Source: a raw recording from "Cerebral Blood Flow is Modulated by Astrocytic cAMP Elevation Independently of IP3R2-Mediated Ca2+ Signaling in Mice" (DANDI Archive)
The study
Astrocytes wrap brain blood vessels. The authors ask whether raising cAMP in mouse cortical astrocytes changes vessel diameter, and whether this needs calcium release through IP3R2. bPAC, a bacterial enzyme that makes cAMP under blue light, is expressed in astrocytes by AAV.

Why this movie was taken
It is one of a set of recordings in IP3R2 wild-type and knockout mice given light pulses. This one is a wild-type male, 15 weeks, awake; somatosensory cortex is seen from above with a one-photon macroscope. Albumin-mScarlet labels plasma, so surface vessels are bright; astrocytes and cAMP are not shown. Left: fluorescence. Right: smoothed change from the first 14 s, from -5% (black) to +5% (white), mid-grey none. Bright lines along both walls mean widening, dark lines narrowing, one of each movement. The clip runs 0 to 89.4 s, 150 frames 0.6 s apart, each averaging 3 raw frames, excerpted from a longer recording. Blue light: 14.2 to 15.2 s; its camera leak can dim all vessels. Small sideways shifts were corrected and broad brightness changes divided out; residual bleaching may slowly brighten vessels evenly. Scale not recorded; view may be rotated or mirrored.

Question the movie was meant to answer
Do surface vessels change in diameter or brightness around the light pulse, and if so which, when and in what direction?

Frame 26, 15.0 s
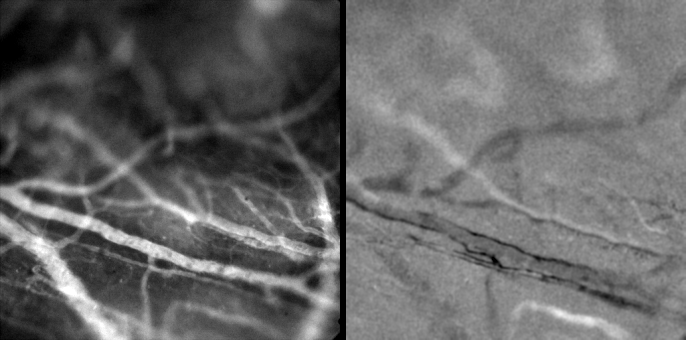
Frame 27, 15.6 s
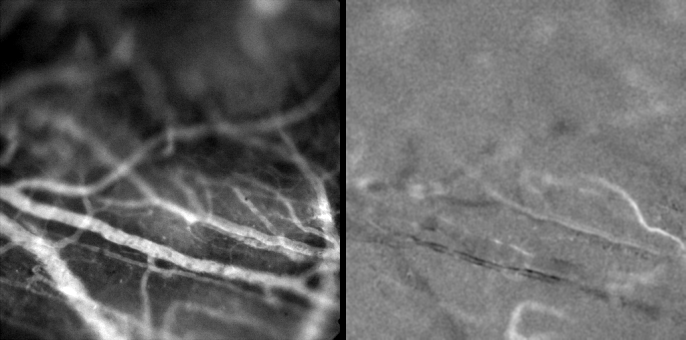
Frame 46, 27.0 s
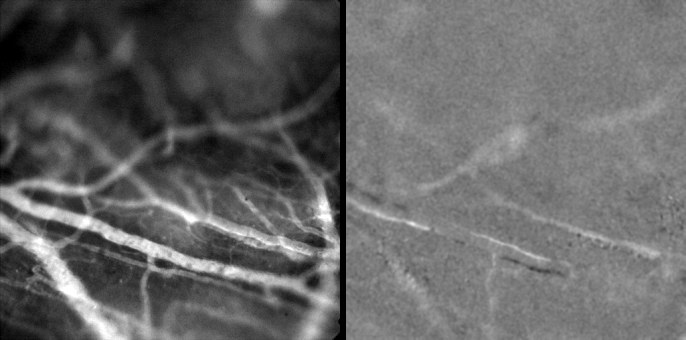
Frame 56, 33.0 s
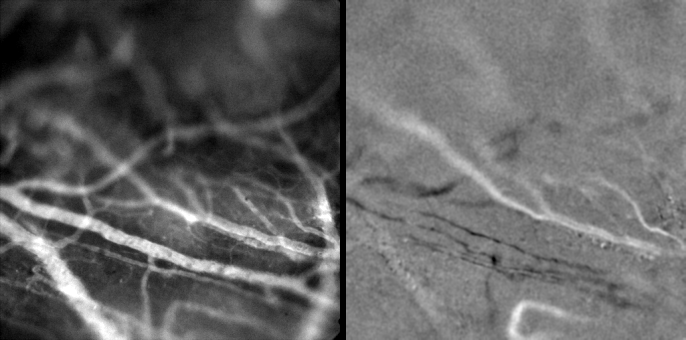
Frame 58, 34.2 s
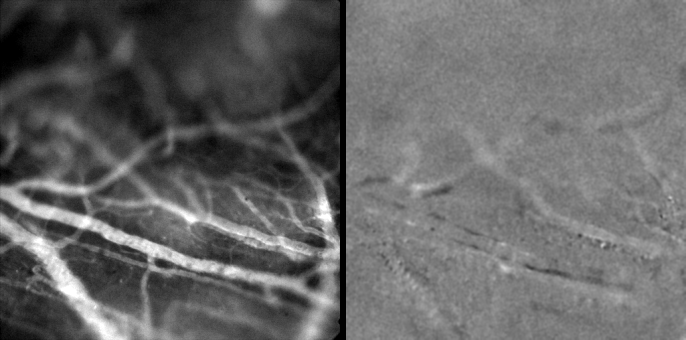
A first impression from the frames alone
Separate non-arterial vessels, including out-of-focus deep ones, brighten together in brief recurring events. Seen: at 15.0, 33.0, 45.6, 58.2 and 72.0 s the oblique vessel brightens across its width, the looping vessel lights up, and soft bright bands appear over the blurred vessels far above, which the notes do not mention. At 15.0, 33.0, 45.6 and 72.0 s the trunk is narrow or only weakly widened; at 58.2 s it is still wide. Widely spaced vessels brightening within one 0.6 s step argues against a chance plasma plug in one vessel. Inference: a field-wide venous event, such as a rise in venous pressure or filling during body movement or straining, or a brief change in red-cell content. A field-wide focus change is the main rival. In most cases an arterial widening follows within about 0.6 to 3 s (16.2, 36.0, 46.8, 58.8, 73.8 s), so the event might be an early sign of an arousal or movement bout.

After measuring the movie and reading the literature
Bright pulses travel along brain surface vessels
In one awake mouse, two vein-like surface vessels brightened briefly again and again, and the bright patch moved along each vessel, which suggests it was carried by the blood rather than caused by a sudden pressure change.

Cause is untested: there is no red-cell, oxygen, breathing, pressure or movement record. What follows separates the seen from the inferred.

Seen. The looping vessel brightens by about 2% at 4 of 4 large events, well above its own noise, while its flanks barely change; the fifth listed event is weaker. The oblique and blurred vessels are correlated with it throughout the clip, also with the listed events removed. Some tissue shares a little of the signal. The five chosen moments belong to a longer series of 15-22 peaks per vessel, some before the light.

The main correction is direction. The bright patch moves from upper left to lower right along the oblique vessel in about 0.8 s, and from the right to the left arm of the loop in about 0.5 s. Delay grows with distance in both, and in neither of two arteries. The expected order holds in 15 of 16 loop peaks and 13 of 16 oblique peaks, although four loop delays are close to zero. Pressure, focus or image shift would not make a patch travel. Blood of different content carried by flow would. As the label is in plasma, fewer red cells is the likeliest content change, with oxygenation the main alternative.

Against this reading, the loop's measured width falls as it brightens, sharpness of one vein region correlates with the loop, and travel in the blurred vessels was not measured.

Could processing have produced it? Dividing out broad brightness probably makes part of the opposition between arteries and veins: after flank correction the loop-trunk link vanishes and a weak oblique-trunk link remains. It cannot order delays along a vessel. Averaging to 0.6 s means the loop delay is below one frame and relies on interpolation, though the front is visible in successive frames; the oblique delay exceeds one frame. The 89 s excerpt, averaging and my slow-trend removal limit any claim of rhythm. That claim is weak anyway: the loop fails the test and the arteries pass it.

Repeats. One of five other movies, the same mouse, shows clear travel in two venules, after redrawn paths. Other mice did not show it convincingly. The claim covers four vessels in two fields of one mouse.

The suggested arterial widening afterwards is not above chance.

The source paper could not be opened. Nearest opened work is irregular red-cell spacing in awake capillaries (PMC8282088); the possible novelty is seeing moving stretches in surface vein-like vessels.

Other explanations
1. Venous pressure or filling (the first reader's first choice): about 7%. Should act across the field almost at once and widen veins; seen are 0.5-0.8 s ordered delays and no widening with brightness.
2. Focus change: about 3%. No consistent sharpness change at the events (LL vein z -1.0, -1.4, -1.6, +2.1, +0.1; dim top -1.9, 1.3, 0.3, 0.4, 0.7), but LL-vein sharpness does correlate with the loop (-0.52). Focus cannot give ordered travel. It could add to the shared part of the signal. The would-refute test on static non-vascular features was only approximated, with vessel-containing regions.
3. Sideways motion: about 1%. Shift SD 0.04-0.06 px, at events at most 0.10 px.
4. Dividing out broad brightness: likely contributes to zero-lag artery-vein opposition (tissue1 and tissue3 against trunk -0.69, -0.67; loop/trunk goes from -0.50, a check, to -0.07 after flank correction). Oblique/trunk stays weakly negative (-0.23, p=0.007). Cannot produce travel.
5. Oxygenation carried in the blood: about 20%, inseparable with one colour.
6. Light pulse or bPAC: under 5%. Peaks occur before the pulse; no unstimulated recording was opened.
7. Aliased breathing as source of the apparent spacing of peaks: unlikely because averaging weakens it, but not testable without the 5 Hz raw frames.

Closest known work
Nearest opened: PMC8282088 (passages), irregular red-cell spacing and stalls in single cortical capillaries of awake mice, with labelled plasma. Same: spontaneous variation in red-cell content. Left as new: bright stretches moving along surface vein-like vessels in wide-field plasma-label movies, with partial linkage between vessels, in one mouse.
PMC6893036 (passages): spontaneous breathing changes alter brain oxygen in awake mice; a possible shared driver, but oxygen was measured.
PMC9606131 (passages): the albumin label and macroscope; the passages read report vessel width, not moving brightness.
PMC10487464 (passages): same preparation, arteriole diameter.
Not opened, abstracts only: PMC7571285 (red-cell partitioning in artificial networks); PMC3935927 (erythrocyte aggregates tracked in human retina).

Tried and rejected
Vessel widths were too noisy for event averages (trunk SD 2.8%; trunk/winding width r=0.20), so arterial timing rests on brightness. Trunk-width lags showed nothing clear. First hand-drawn paths in rec_16130402 missed the venules and gave meaningless lags; redrawn and snapped to the vessel, they gave ordered lags, so that replication used a second, chosen path. Seed maps in rec_16130402 and rec_16130396 were uninformative. No duplicate frames; saturation negligible. Two planned searches, on Mayer waves and venule haematocrit, were refused at the limit.

